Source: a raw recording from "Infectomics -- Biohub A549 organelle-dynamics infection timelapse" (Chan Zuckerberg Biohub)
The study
Live A549 human lung adenocarcinoma cells carrying a fluorescent reporter are filmed on Mantis, a combined label-free and light-sheet microscope, to follow cell organisation with and without flavivirus infection. With this marker the plate has uninfected wells and wells given dengue virus (MOI 5).

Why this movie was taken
It is one of 8 uninfected fields, the reference for the dengue fields; no virus or vehicle was added. Nobody chose it for what it shows. Top panel: fluorescence, green = G3BP1 (cytosolic; gathers in stress granules), magenta = mCherry viral infection sensor. From general knowledge, not the record, such sensors are anchored in the endoplasmic reticulum and enter the nucleus once cut by the viral protease. Bottom panel: label-free phase of the same field, one plane. 125 frames, 10 min apart, from 4.5 to 25.17 h after the other wells were infected; 0.177 µm per pixel. Fluorescence is a projection that may not span the cells' whole depth, shown at fixed contrast with gamma 0.7; bright parts can saturate. Bleaching, drift and focus are not corrected. Other B3 fields may overlap this one.

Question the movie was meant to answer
Without virus, how do the distribution and brightness of G3BP1 and of the sensor, and the cells' shape, movement, division and survival, behave over about 21 h of imaging?

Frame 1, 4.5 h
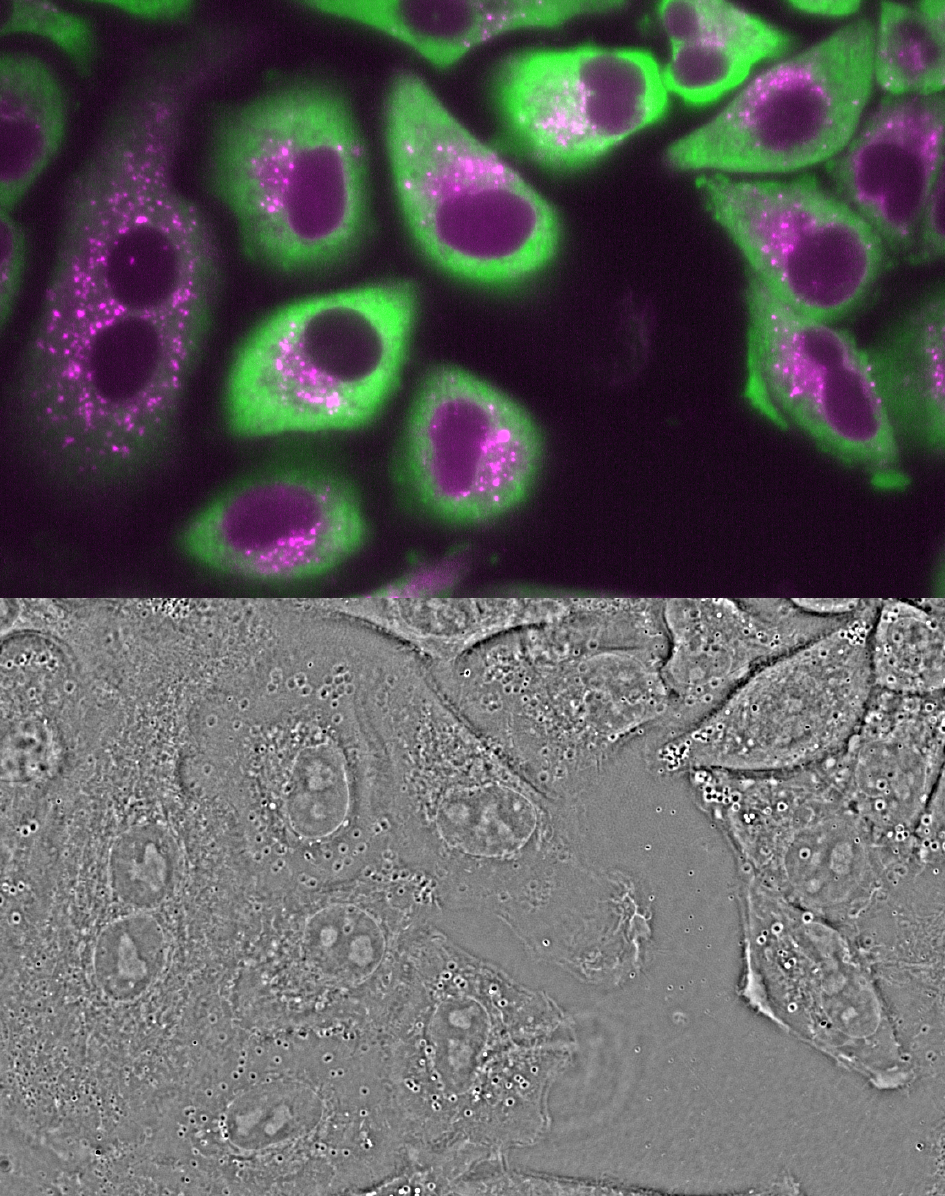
These A549 cells, a lung epithelial tumour line, carry two reporters of how a cell meets a virus. G3BP1 is an RNA-binding protein that is normally dispersed in the cytosol. When stress stalls translation and releases mRNA from ribosomes, it condenses with that RNA into stress granules. The mCherry sensor should sit on endoplasmic reticulum and move into the nucleus once viral protease cuts it. With no virus here, the movie tests how stable both readouts are on their own.

The cells look unstressed: G3BP1 fills the cytoplasm smoothly, stays out of the nuclei and forms no clear granules, though its level differs widely between neighbours, probably through uneven reporter expression. The sensor gathers in puncta beside the nucleus rather than in an ER-like network; these may be lysosomes or Golgi-region vesicles holding mCherry, which resists degradation. Many nuclei already hold diffuse sensor signal while a few are nearly empty, so nuclear mCherry alone cannot signify infection.

Phase shows intact nuclei with prominent nucleoli, many vesicles or lipid droplets, and thin lamellae spreading beyond the visible G3BP1 into cell-free space. One large, flat cell has two nuclei, low G3BP1 and widely scattered puncta, suggesting an earlier failed cytokinesis or fusion. No cell is clearly in mitosis.

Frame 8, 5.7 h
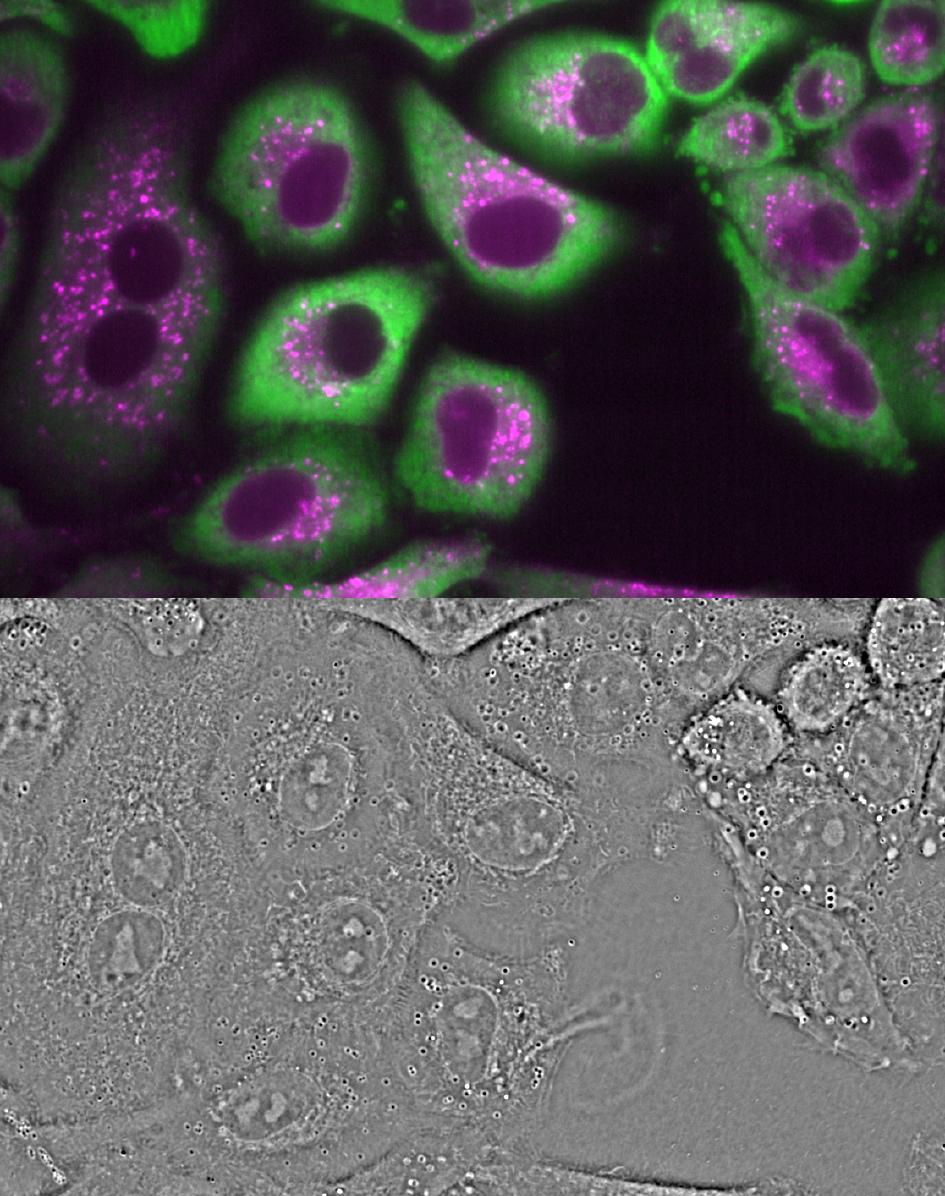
One cell at the crowded edge completed mitosis, showing that the uninfected culture is cycling. At 4.5 h it was spindle-shaped with a sensor-bearing nucleus. It had rounded by 4.8 h, when G3BP1 spread across it and the nuclear outline was lost, as expected after envelope breakdown, and two daughters were present by 5.2 h. It was probably already preparing to divide at 4.5 h. Both daughters inherited sensor puncta and diffuse G3BP1. At 5.7 h they are still small and rounded, but their fringed edges suggest they are beginning to respread.

Cells bordering the gap repeatedly push out and withdraw thin lamellae, probably through bursts of actin assembly. One broad lamella folded back and largely collapsed by 5.2 h, while a neighbour's ruffle swelled, retreated and formed again. G3BP1-filled knobs on the right-hand cells lie at their edges, so they are more likely blebs or small protrusions than stress granules. Non-dividing cells keep smooth G3BP1 and perinuclear puncta.

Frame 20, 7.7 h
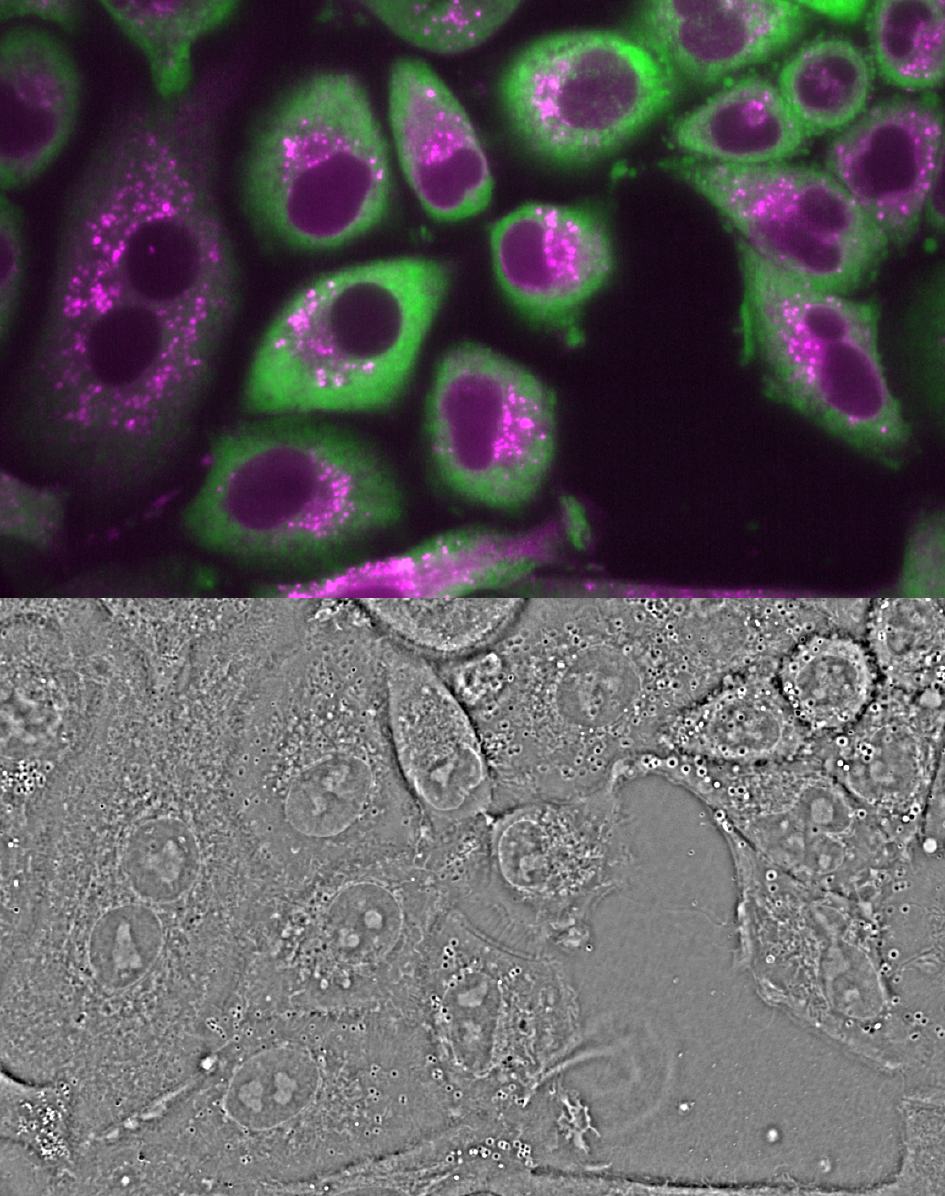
A second division follows, and it shows that nuclear sensor can be lost and regained without virus. The cell at the gap's upper border still had an intact, sensor-filled nucleus at 6.2 h. By 6.3 h its envelope had broken down, and diffuse sensor and G3BP1 mixed through the cell. At 6.7 h it was round, with a band depleted of sensor, almost certainly the metaphase chromosomes. A furrow had split it by 6.8 h, and at 7.0 h sensor already filled both re-formed nuclei at close to its later level while G3BP1 stayed largely outside. The diffuse sensor pool is therefore probably imported within about 10 minutes of the split, as soon as envelopes re-form.

Sensor puncta scattered during mitosis, then gathered in each daughter largely on the side facing away from its sister, as expected if vesicles collect near the centrosome. No G3BP1 granules are evident.

Of the earlier daughters, one has flattened into a lens shape while the other remains round. A cell at the top edge has now rounded and lost its nuclear outline, so it is probably entering mitosis.

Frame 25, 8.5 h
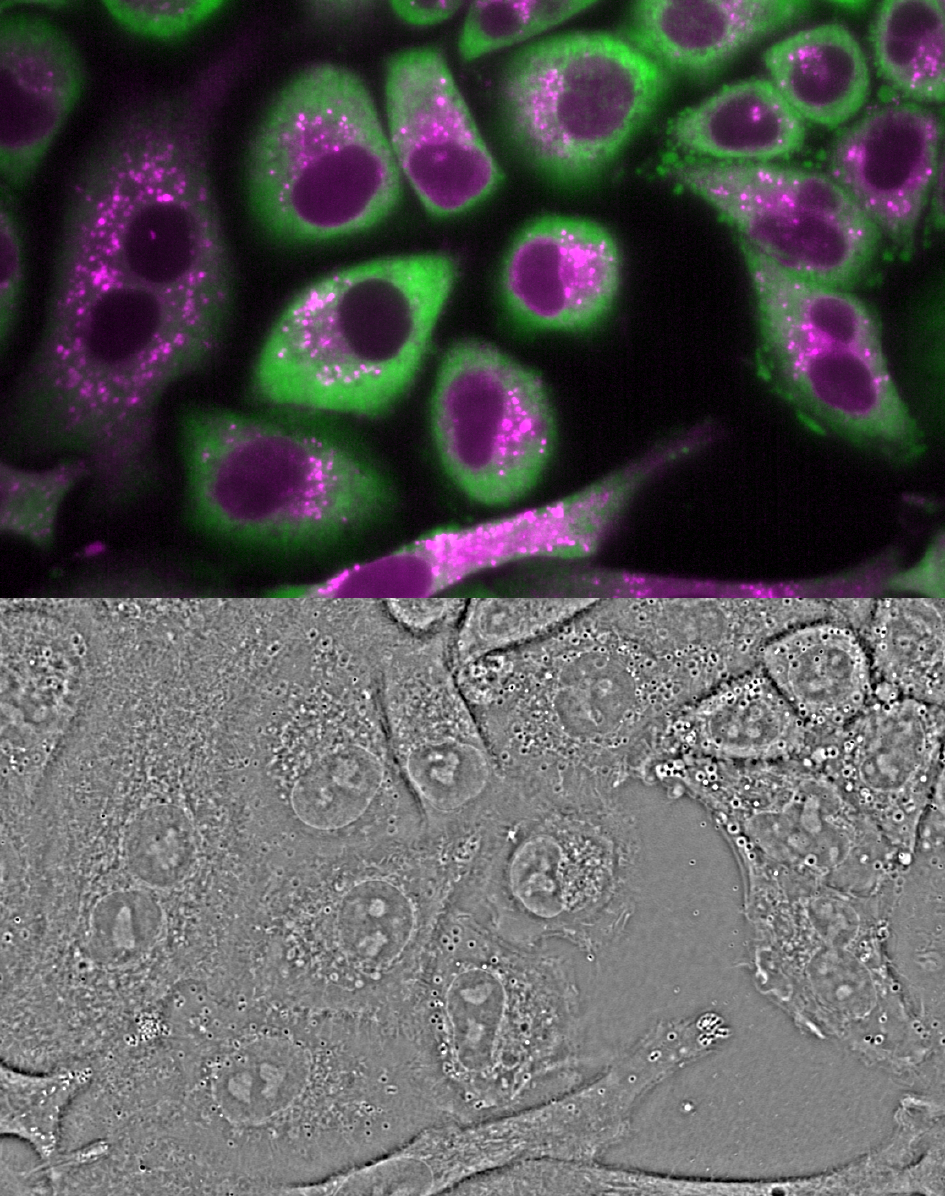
A sensor-rich spindle cell is crawling into the gap, first extending its front and then bringing its body forward. Its ruffling tip advanced about 30 µm in half an hour, reaching its limit by 8.2 h, then narrowed and nearly stopped as its nucleus and punctate cytoplasm moved into view. This fits actin-driven extension followed by contractile pulling, though neither force is measured. G3BP1 patches marked the thick, folded ruffle and faded as it collapsed, so they probably reflect cytosol volume rather than stress granules. Phase-dense vesicles or droplets travelled into the tip.

The rounded top-edge cell did divide, giving two daughters by about 8.2 h; one now has a sensor-filled nucleus.

Earlier daughters keep reattaching. The rounder one from the first division is now polygonal against its neighbours. The second pair differs: one has broadened, while its sister at the gap withdrew its G3BP1-filled protrusions but spreads a thin lamella around a compact body. Elsewhere G3BP1 remains smooth and the binucleate cell is unchanged.

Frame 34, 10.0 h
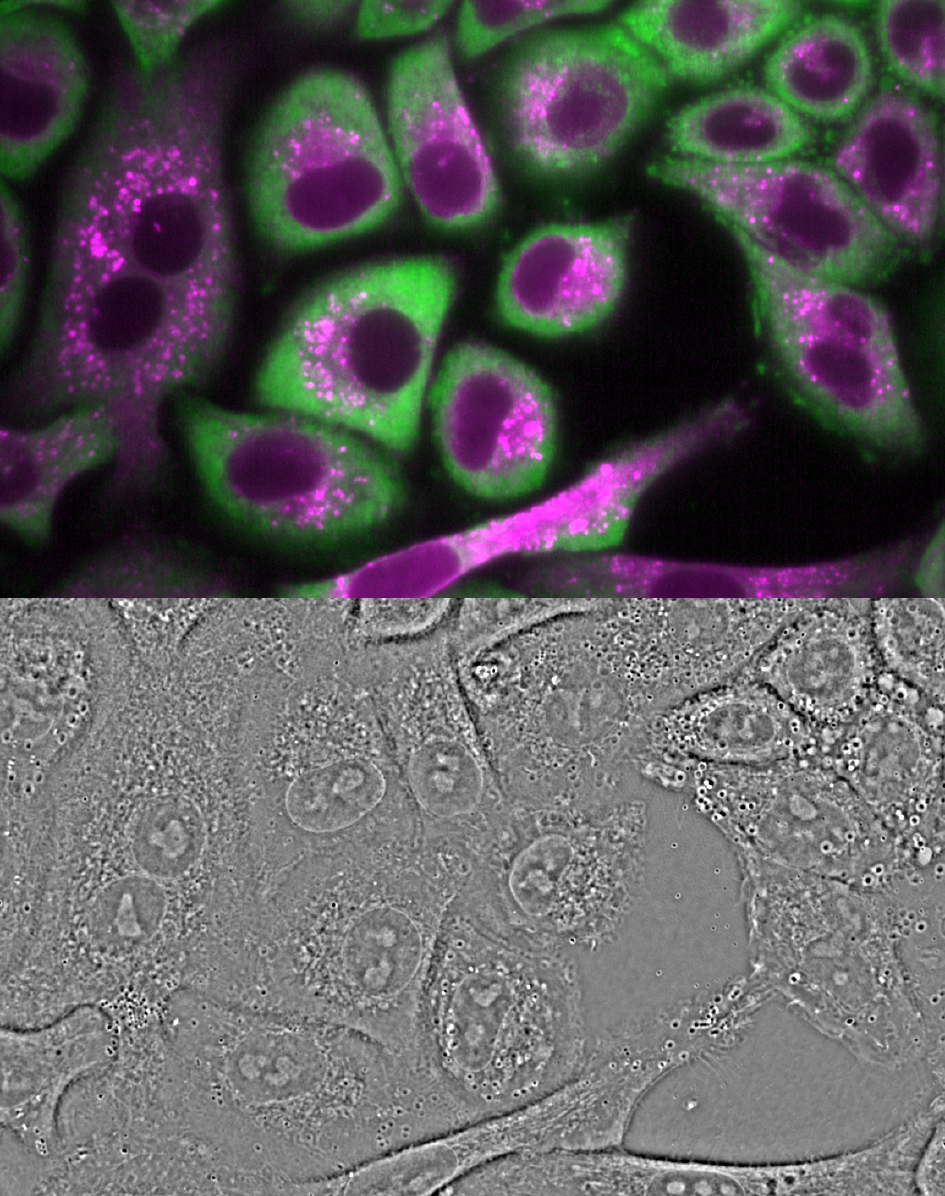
The spindle cell bridges the gap on a second attempt. Its vesicle-filled tip first drew back roughly 10 µm by about 9.0 h, then ruffled and advanced again, reaching the right-hand cells by 9.8–10.0 h and splitting the cell-free space in two. Renewed actin assembly probably drove the advance, and contact may now steady the tip, although neither a junction nor its strength can be judged here. Its cytoplasm narrowed while the sensor signal brightened, probably because puncta were packed into a thicker, narrower body.

The compact daughter at the gap is polarising: its rounded G3BP1 outline has become angular, with a point and ruffled lamella facing open space. In the binucleate cell, some sensor puncta crowd beside the junction of its two nuclei from about 9.5 h, but most stay spread through the cytoplasm, so this looks like local vesicle movement rather than wholesale gathering.

G3BP1 stays smooth, and the right-hand cells' edge knobs have changed and become fewer, supporting protrusions rather than stress granules. No new division is evident.

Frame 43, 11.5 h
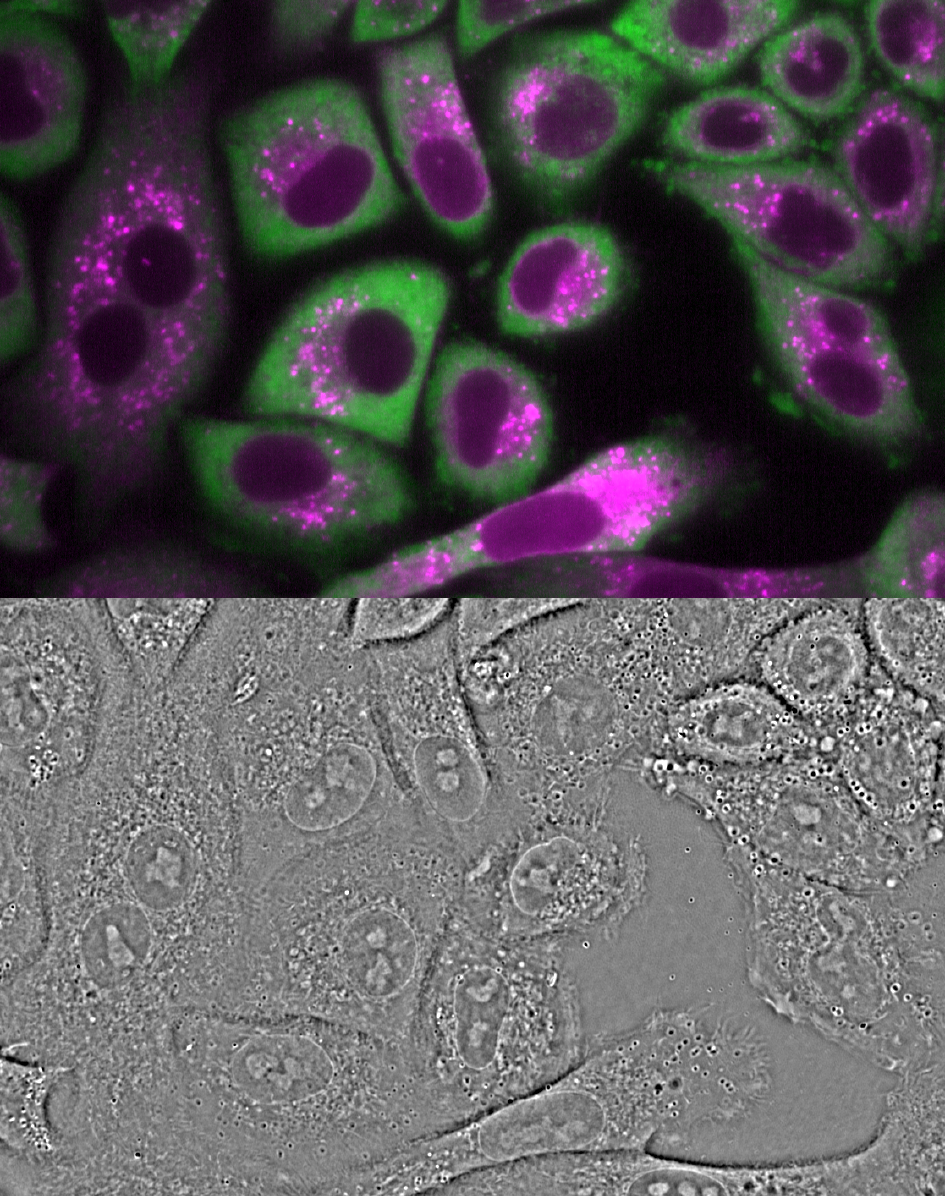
The spindle cell releases its bridge and converts a narrow front into a broad lamella, so the contact reported at 10.0 h did not stabilise its tip. The tip detaches from the right-hand cells, reopening the cell-free space, and the front shortens. From 10.8 to 11.2 h it throws out ruffles, whose G3BP1-filled folds are gone by 11.5 h, as expected for thick cytosol rather than stress granules. A fringed fan then spreads ahead of the punctate cytoplasm. The nucleus crept about 10 µm by 11.2 h, then jumped about 15 µm in the next 20 minutes. This suggests that the rear adhesions yielded to contractile pulling, although neither is labelled.

The compact daughter's point toward the gap disappeared by 10.2 h. A point then formed on its opposite side and was lost too, so it has not polarised stably. The binucleate cell's puncta shift position but remain about as widely spread as before. The cell at the lower left is withdrawing. No cell divides, and cytoplasmic G3BP1 stays smooth.

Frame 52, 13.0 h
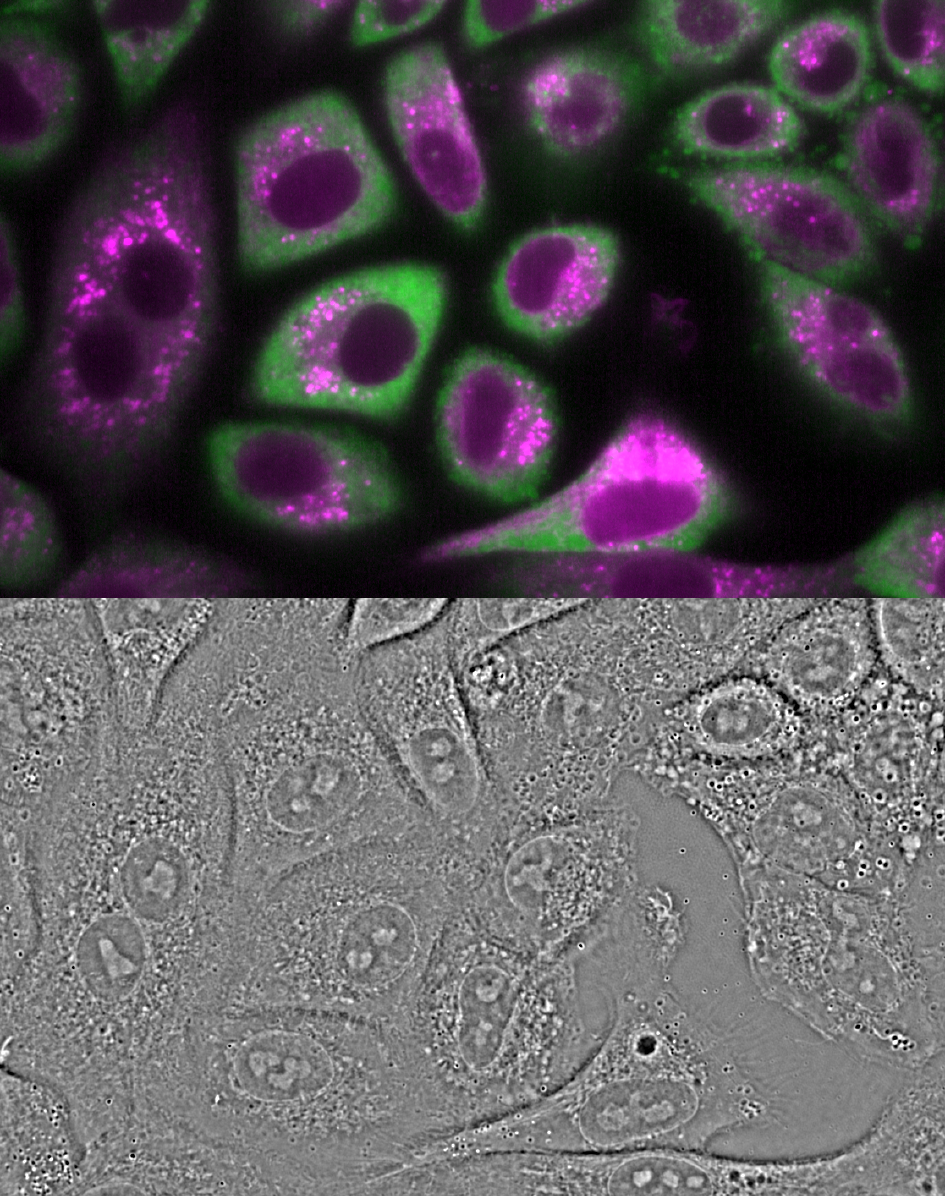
The spindle cell reorients rather than continuing along its path. The fan reported at 11.5 h survived to about 12.0 h, then folded into ruffles. From 12.5 h the cell became triangular, and its sensor-rich cytoplasm swung from ahead of the nucleus to the side facing the gap. A new lamella spreads that way, with sensor-bearing ruffles probably its own. The nucleus advanced about 17 µm in all while the tail thinned and shortened, consistent with a new actin-driven front and continued rear retraction.

A large round body excluding both markers became conspicuous beside the nucleus at 12.8 h. Its arrival after the ruffles collapsed suggests a macropinosome, but a lipid droplet or other vacuole is possible.

The compact daughter drew in its lamella around 12.0 h, then respread it. Sensor puncta are now densest beside the binucleate cell's upper nucleus.

G3BP1 dims and blurs in upper and right-hand cells, but their nuclei look intact in phase, so a shifted optical section is likelier than protein loss. No stress granules or divisions are evident.

